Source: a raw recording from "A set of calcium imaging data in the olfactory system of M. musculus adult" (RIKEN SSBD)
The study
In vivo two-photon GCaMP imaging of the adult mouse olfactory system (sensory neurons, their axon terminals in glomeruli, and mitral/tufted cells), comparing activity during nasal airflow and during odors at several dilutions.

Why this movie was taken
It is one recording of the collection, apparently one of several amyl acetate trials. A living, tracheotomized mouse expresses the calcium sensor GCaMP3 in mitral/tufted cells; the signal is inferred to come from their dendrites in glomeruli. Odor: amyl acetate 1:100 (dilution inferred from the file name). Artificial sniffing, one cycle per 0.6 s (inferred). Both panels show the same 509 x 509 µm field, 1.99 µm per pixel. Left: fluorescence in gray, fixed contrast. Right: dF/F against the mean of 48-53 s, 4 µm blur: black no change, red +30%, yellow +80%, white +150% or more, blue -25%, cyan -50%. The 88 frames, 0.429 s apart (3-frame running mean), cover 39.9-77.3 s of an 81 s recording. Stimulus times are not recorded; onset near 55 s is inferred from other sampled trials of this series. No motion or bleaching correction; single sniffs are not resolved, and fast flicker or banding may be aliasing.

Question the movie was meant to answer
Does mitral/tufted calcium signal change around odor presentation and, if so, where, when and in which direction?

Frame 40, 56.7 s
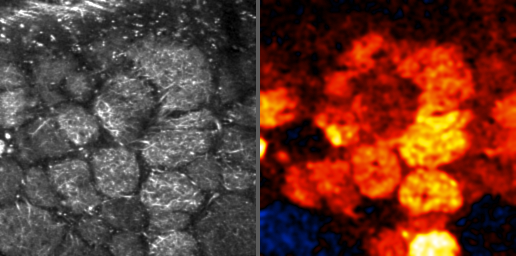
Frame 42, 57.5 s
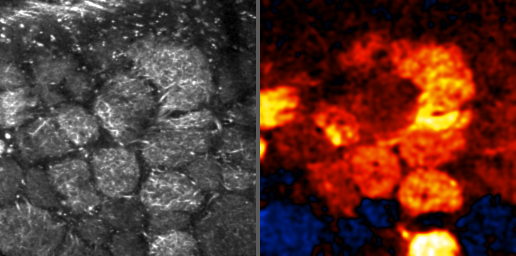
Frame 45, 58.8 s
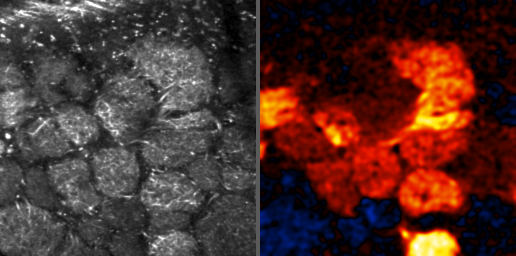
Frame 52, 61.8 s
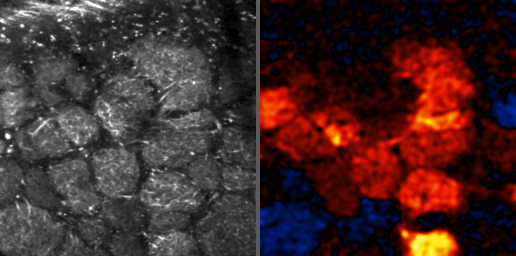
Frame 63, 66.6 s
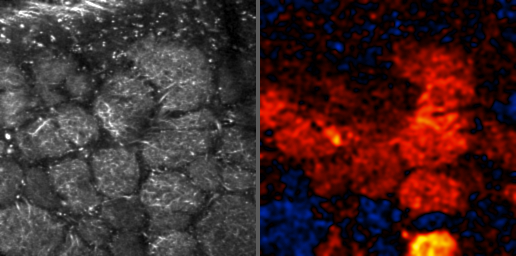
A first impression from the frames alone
A glomerulus loses its early response, regains it, and ends as the strongest after the probable odor offset. Seen: this tuft is among the brightest at 56.7 s, drops sharply by 57.5 s and stays modest. It recovers partly by 64-65 s, remains lit through the 67-68 s switch, and is the brightest tuft from about 73 s to the end, when the strip and upper-right tufts have faded. Notes give about 67% to 36% early and about 43% at 77.3 s. Established: GCaMP3 decay cannot raise a signal or hold it for ten seconds. Inference: drive is probably held down during odor, by local or presynaptic inhibition or by receptor saturation/depolarization block at high dose, and grows as odor concentration falls. The last idea predicts a larger sustained response at lower dilutions.

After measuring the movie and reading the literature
One smell unit brightens again after the odor
In 3 of 3 trials of one mouse, one strongly odor-excited glomerulus fell to about 40% of its first peak within about two seconds, stayed there, then rose by about a third some two seconds after the odor probably ended, while the other excited regions measured fell or stayed flat; the cause is untested.

A glomerulus is where sensory axons of one receptor type meet the mitral/tufted (M/T) dendrites that carry their message onward. This report concerns one glomerulus in one mouse, seen in three amyl acetate trials.

The decisive tests for a cause could not be run. No odor or airflow trace, dilution series, clean-air trial or axon-terminal movie was available. What follows is therefore a solid time course with an open mechanism.

What is seen. With the adjoining strip excluded, the glomerulus doubles its signal at odor onset and drops to 39-49% of that peak at 58-59 s, then holds a plateau. The first reader's partial recovery at 64-65 s is not there. At about 67.5 s two tufts collapse, the best sign of odor offset. About two seconds later, at 69.6-70.0 s, the target rises by 0.12-0.16 dF/F and stays up to about 76 s, in 3 of 3 trials. Of 14 hand-drawn ROIs excited at onset in every trial, it is the only one that clearly rises; one weak region changes by 0 to 0.05 and the rest fall or stay flat.

What speaks against a special event. All three ROIs that were not excited at onset rise by 0.09-0.20 at offset, as much as the target, though at 67.4-68.3 s. Several tufts show a brief bump then. Something widespread happens at offset. Nor is the early drop unusual: four other excited ROIs drop at least comparably and never return. The target's onset is not distinctly early.

Could processing make it? Drift, texture, saturation, copied trials, baseline choice, gamma and septum bleed do not explain it. The three-frame mean blurs timing by about a second but cannot make a step lasting six seconds. An unrecorded change in sniffing at offset remains possible. The excerpt ends at 77.3 s, so the end of the rise is unseen.

What it may mean (inference). Drive to these dendrites probably grows once odor is off. Inhibition that holds the glomerulus down during odor and lifts afterwards fits best, whether set by odor dose or released as other glomeruli shut off; the suppressed regions' recovery favors a shared release, the target's two-second lag does not. Recovery of the sensory neurons is a strong rival.

What is known. PMC11908152 finds reduced high-dose responses in nearly half of M/T glomeruli, by comparing doses, and says its drop is not rapid adaptation. PMC8059884 shows diverse, reproducible dynamics and little evidence for lateral suppression. Left as new, in the passages read, is the delayed and sustained rise of one whole M/T glomerulus after odor. The source paper was not found, so whether it plots this is unknown. I rate it a new case of a known kind.

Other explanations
1. Sensory-neuron adaptation, saturation or block at high dose, with recovery as odor falls (about 25%). For: strong truncation also in 4 other excited ROIs; glutamate input and M/T calcium closely matched in PMC8059884; habituation traced to reduced peripheral input in PMC4585128. Against: only 1 of 5 truncated ROIs regains signal, which different receptors could still explain. Untested.
2. A change of airflow, valve or background signal at offset (about 12%). For: several tufts bump at 67.4-68.3 s, and the lower-right ROI, near baseline during odor, rises +0.10 to +0.14 at about 68 s, so something widespread happens. Against: the target rises later, by 1.3-2.6 s, and not with the bump.
3. Focus, motion, display, averaging or bleed-through (about 3%). Drift, texture, saturation, other baselines and septum checks go against it. The 3-frame mean (about 1.3 s) blurs timing but cannot make a step lasting at least 6 s. Aliasing of the inferred 0.6 s sniff gives a beat of about 1.5 s if regular; a change in sniff rate at offset cannot be excluded without a flow trace.

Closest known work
Nearest: PMC11908152 (opened, passages). Same: two-photon M/T glomeruli, related odor (isoamyl acetate), weaker but still excited responses at high dose in nearly half of glomeruli. Differs: separate doses compared, awake, GCaMP6f; it says the drop is not rapid adaptation, whereas here it follows a full onset peak within a trial, which is a mismatch. What is left as new: the delayed, sustained rise after offset in one whole M/T glomerulus.
PMC8059884 (opened, passages): reproducible transient, facilitating and slowly ending glutamate responses on M/T dendrites; no drop-plateau-late rise in passages read; little evidence for lateral suppression.
PMC6397952 (opened, passages): M/T cells signalling concentration decrements; spikes in single sniffs, not a sustained glomerular signal.
PMC3578271 (opened, passages): transient OFF responses to isoamyl acetate in juxtaglomerular neurons.
PMC4585128, PMC5951802 (opened, passages): habituation in prolonged odor; no post-offset rise in passages read.
PMC3610170 (opened, passages): apparent offset responses caused by sniff bursts, awake; a reminder that flow must be known.
PMC5890244, PMC8578712 (opened, passages): affinity-dependent M/T responses; presynaptic inhibition sets gain rather than inhalation-linked timing.
PMC3761593 (odor afterimage): not open, a lead only.

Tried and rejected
Whole tuft as first outlined: its top rows belong to the strip. Recovery at 64-65 s: absent. 'The target's early onset marks it as sensitive': withdrawn as support; two ROIs start earlier and others are within timing error. 'Truncation is unusual': withdrawn; 5 of 14 excited ROIs are truncated to below half of peak. 'Only the target rises after offset': narrowed to excited ROIs, since 3 of 3 non-excited ROIs rise too. Motion, focus, copied files, baseline choice, gamma and spread from the lower neighbor: rejected.

